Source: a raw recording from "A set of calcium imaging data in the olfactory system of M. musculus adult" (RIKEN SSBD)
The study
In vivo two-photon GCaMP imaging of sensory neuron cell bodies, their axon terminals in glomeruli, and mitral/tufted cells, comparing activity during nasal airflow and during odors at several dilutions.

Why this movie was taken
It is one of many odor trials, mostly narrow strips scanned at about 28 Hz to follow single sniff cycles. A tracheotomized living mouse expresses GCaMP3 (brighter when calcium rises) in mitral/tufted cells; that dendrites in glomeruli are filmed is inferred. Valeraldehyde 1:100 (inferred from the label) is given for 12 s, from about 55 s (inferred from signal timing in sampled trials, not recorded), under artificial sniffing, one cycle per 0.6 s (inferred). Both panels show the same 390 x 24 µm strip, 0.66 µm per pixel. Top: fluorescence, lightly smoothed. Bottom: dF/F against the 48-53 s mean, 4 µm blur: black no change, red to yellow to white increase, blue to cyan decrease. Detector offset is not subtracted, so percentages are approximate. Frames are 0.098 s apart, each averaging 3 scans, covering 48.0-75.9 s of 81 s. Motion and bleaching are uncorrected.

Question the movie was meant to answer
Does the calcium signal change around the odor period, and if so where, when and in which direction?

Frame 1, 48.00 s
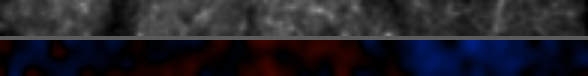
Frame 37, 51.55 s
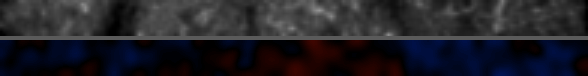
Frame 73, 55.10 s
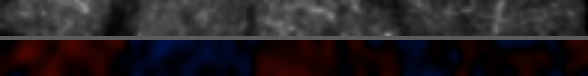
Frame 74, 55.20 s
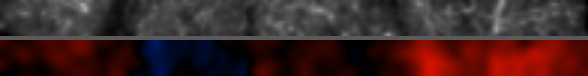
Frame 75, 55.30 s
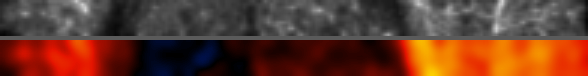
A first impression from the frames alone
The third glomerular territory changes sniff phase during odor and returns to its earlier phase within about one and a half sniffs. Frames: before odor the third and fourth territories alternate (for example 49.58 s against 50.37 s). From about 56 s they pulse nearly together. After the 66.7 s upswing the third's next rise comes at 67.7-67.8 s, about 1 s later, which is not a whole 0.6 s cycle, and from then on it again opposes the fourth (72.65, 74.42, 75.01 s). The jump is abrupt, with no gradual slide visible in the notes' timing. Established: airflow and odor can both drive sensory neurons, and mitral/tufted cells have phase preferences. Inference: this glomerulus may have two drives at different sniff phases, one from airflow and one from odor, with the stronger setting the phase; or inhibition may gate which one wins.

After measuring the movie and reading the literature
Odor shifts one glomerulus's rhythm within the sniff
In 3 of 4 recordings of one strip in a mouse given artificial sniffs, one olfactory bulb glomerulus that pulsed opposite to its neighbor in plain air pulsed nearly with it during odor and was opposite again about one second after its last odor pulse; in the fourth it became opposite only after the odor.

What is untested comes first. No nasal pressure trace, air-only trial, sensory terminal imaging or inhibition block exists here, so the cause of the phase change is inferred. All four movies show one strip, one odor and one dilution.

Air is drawn through the mouse's nose once every 0.6 s (inferred from the record; rhythm measured). In the main movie the third territory peaks about half a cycle from the fourth before odor (+166 deg), leads it by only 54-71 deg during valeraldehyde, and is opposed again afterwards. Its last odor pulse and its next pulse are 1.07 s apart, and the 0.6 s rhythm continues from there. The fourth moves only about 30 deg. The reader's core observation is real, though 'nearly together' hides a lead of about 0.1 s.

The jump at odor end is in 4 of 4 movies; the full sequence is in 3 of 4. In FOV2_1 the third territory was roughly in phase with the fourth before odor and opposed only afterwards, in both halves of the baseline and both halves of the strip. So 'returns to its earlier phase' holds in 3 of 4. Motion, spill and frame averaging do not explain the opposed rhythm.

The favored account is that an air-linked rhythm and a larger odor rhythm add, so the air rhythm reappears when odor drive decays. Subtracting the after-odor rhythm leaves a remainder within 6 deg of the first territory's odor phase in 4 of 4, and the sum predicts peak times around offset to about 0.13 s. Several measurements go against it. Subtracting the pre-odor rhythm leaves a remainder 11-18 deg early. The same subtraction does not bring the fourth territory to the first's phase. A simple 25-55 ms lead fits the odor window better in 4 of 4, and 13-21% of arbitrary phases do as well. Addition is therefore only the leading candidate; a true change of latency and rhythmic inhibition remain open.

Summed air and odor inputs over respiration phase were already modelled in rat (PMC2258318), and odor-evoked phase advance is known in mouse (PMC7378796). The likely source paper, titled for mechanosensory phase coding, could not be opened, and its link to these files is inferred. Left as new against what I could read is the quick return at odor end and one trial in which the opposed rhythm was missing at first. The second could mean one odor exposure changes how a glomerulus follows air, but it is a single event with a different baseline image.

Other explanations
1. Inhibition-shaped timing (about 25%; could supply the opposed rhythm in the sum). For: T3 and T2 stay brighter after odor and T3's trough falls at T4's peak; opposed amplitude is about 8-14% of mean F in trials 3-5. Against: inhibition was not measured, and calcium cannot separate it from excitation at another phase.

2. Odor-specific latency replacing the air rhythm, a true switch (about 25%). For: a pure lead fits the odor window better in 4 of 4. Against: in trial 1 the lead over T1 starts at zero and grows, so a fixed latency is not enough; a latency that changes with adaptation is not excluded.

3. Sniff pump shifted or irregular (under 3%). Against: T4 keeps one 0.6 s clock within about 35 deg across onset and offset in 4 of 4. No pressure trace exists.

4. Motion, spill, projection or averaging (under 2%). Against: uniform phase across T3, 1-3 px drift, spill subtraction leaves 167-170 deg in trials 3-5, rows agree. Averaging 3 scans into 0.098 s frames gives 6 samples per cycle, enough for the 0.6 s rhythm, and blurs all territories alike. Slow GCaMP3 decay delays and smooths phase but should do so in all territories. Depth changes were not testable.

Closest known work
- PMC2258318 (opened, passages read): nearest opened paper for the explanation. Rat M/T responses are modelled as air input plus odor input, each a function of respiration phase, through a sigmoid. Same: the addition idea. Differs: spikes and mixtures; no phase return at offset in the passages read.
- PMC7378796 (opened): nearest opened paper for the observation. Putative mitral cells fire earlier in the sniff during excitatory odors (207 against 269 ms after inhalation). Same: odor changes sniff phase. Differs: single-cell electrophysiology, a smaller shift, no offset.
- PMC3027679 (opened, passages read): airflow alone imposes a respiration pattern on some M/T cells. Differs: no odor-caused phase change in the passages read.
- PMC8059884 (opened, passages read): glomerulus-specific latencies of glutamate input, some slow returns after offset. Differs: no opposed air rhythm in the passages read.
- Iwata et al. 2017 (no PMC id found, not opened): probably the same data and main claim.
LEFT AS NEW against the opened papers: the return within about one second at odor end in one glomerulus, and the missing opposed rhythm in trial 1.

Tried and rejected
- Sniff-clock jump: rejected by T4's near-steady phase.
- Motion, spill, repeated or saturated frames: rejected.
- Gradual slide back after odor: not seen in 4 of 4.
- Fixed sum as a decisive test: not decisive, and the pre-odor subtraction and the T4 control do not give the same match.
- T2 as a second example: roughly in phase with T3 after odor, but too weak before odor to judge.
- Finding the source paper in open text: failed.

